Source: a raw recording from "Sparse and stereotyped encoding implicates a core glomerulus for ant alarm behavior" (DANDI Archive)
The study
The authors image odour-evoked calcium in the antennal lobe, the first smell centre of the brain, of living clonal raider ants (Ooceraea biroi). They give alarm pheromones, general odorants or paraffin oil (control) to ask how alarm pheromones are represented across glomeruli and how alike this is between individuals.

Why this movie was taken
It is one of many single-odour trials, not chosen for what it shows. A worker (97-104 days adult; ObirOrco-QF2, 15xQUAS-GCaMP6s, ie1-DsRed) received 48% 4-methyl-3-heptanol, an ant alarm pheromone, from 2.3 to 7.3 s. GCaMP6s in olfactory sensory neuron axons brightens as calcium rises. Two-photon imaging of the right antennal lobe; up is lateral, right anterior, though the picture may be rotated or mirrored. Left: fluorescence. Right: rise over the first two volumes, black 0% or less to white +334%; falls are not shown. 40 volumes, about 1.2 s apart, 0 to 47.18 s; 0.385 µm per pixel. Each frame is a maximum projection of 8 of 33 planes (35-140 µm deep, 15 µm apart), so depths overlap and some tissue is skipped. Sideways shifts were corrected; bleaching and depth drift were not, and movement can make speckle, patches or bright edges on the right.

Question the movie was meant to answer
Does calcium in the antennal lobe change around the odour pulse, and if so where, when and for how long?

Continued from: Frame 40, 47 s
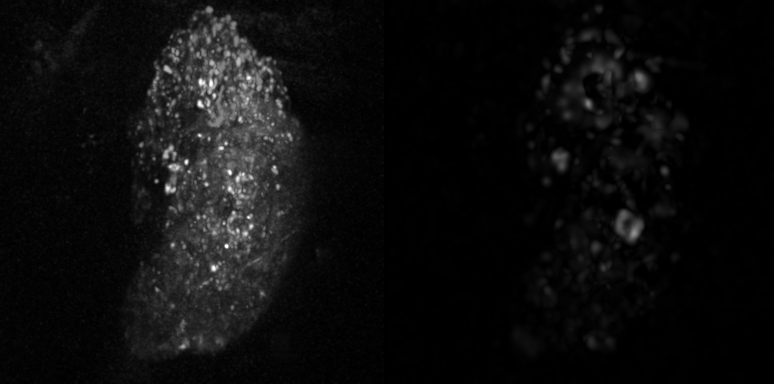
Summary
Olfactory sensory neurons sharing a receptor usually send axons to one glomerulus. Odour opens receptor–Orco channels, spikes reach the terminals, and calcium entry brightens GCaMP6s, so this movie reports the lobe's input. Before the pheromone (2.3–7.3 s), resting terminals outlined the lobe without a strong rise. Patches toward the narrow end at about 4–5 s could look like a response, but later vanished and returned together, matching depth movement.

The convincing response came late: a mid-lobe glomerulus showed a faint halo near 7.2 s, became a bright ring by 8.4 s and held a plateau from about 11 to 19 s, partly clipped at the top of the scale. It then declined slowly, already visible by 23–30 s at constant depth, to about a third of its plateau rise at 47 s. A broad-end patch rose alongside it, peaked at about 17–23 s and was nearly gone by the end. A small neighbour rose in the same volume as the ring, peaked near 10 s and faded gradually. Lingering odour or prolonged firing probably sustained the input. The brain moved in depth throughout, with abrupt steps at 10, 25, 27, 31, 45 and 47 s.

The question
Largely answered for this trial. Calcium very probably rose in one mid-lobe glomerulus, from about 7–8 s (near the nominal pulse end) until the recording stopped, so full duration is unknown. The ring is absent at 0 and 5 s, strong at 23 s, and still present at 35 s in a depth position resembling 0 s, which argues against movement creating it. The decline holds between volumes at matching depth and exceeds the lobe's general dimming of roughly a tenth. The broad-end patch and small neighbour are probable weaker responses: in a second trial of the same odour in this ant, all three places brighten again at 7–10 s. Another alarm pheromone, at lower concentration in this ant, leaves them dark and instead brightens the central cluster; paraffin oil in another ant gives patches and speckle but no comparable responding ring. Few responding glomeruli fit earlier findings for this pheromone [PMC11265976], but apply here only to sampled planes, and odour specificity would need matched doses and this ant's own control.

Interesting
1. The main glomerulus responds about 5 s after nominal onset and stays active about 40 s after the pulse. The lag is probably delivery: same-odour trials in two other ants also start at about 7–8 s, and a similar delivery system had a 3 s delay [PMC11265976]. I am confident of the persistence, but not its cause; lingering odour and persistent receptor firing both fit. Measuring odour at the antenna while recording antennal spikes, with repeated doses and paraffin oil controls, would separate these.

2. Calcium rises mainly around the glomerulus's rim, in more than one depth position (23 and 35 s). Sensory terminals may concentrate there, as in honeybees [PMC4148592], leaving a core for other neurites. I am moderately sure, because at 31–34 s another slice looks filled. Dense z-stacks with presynaptic and projection-neuron labels would test it.

3. The lobe wanders through a range of depths rather than switching between two: terminal patterns at 33–34 s resemble 1 s, those at 10, 25, 36–40 and 45 s are intermediate, and those at 5, 23 and 47 s lie toward the other end. Muscle or gut contractions might move the brain. I am fairly sure of the movement, but guessing its cause. Faster volumes with a calcium-insensitive marker and simultaneous muscle video would test it.

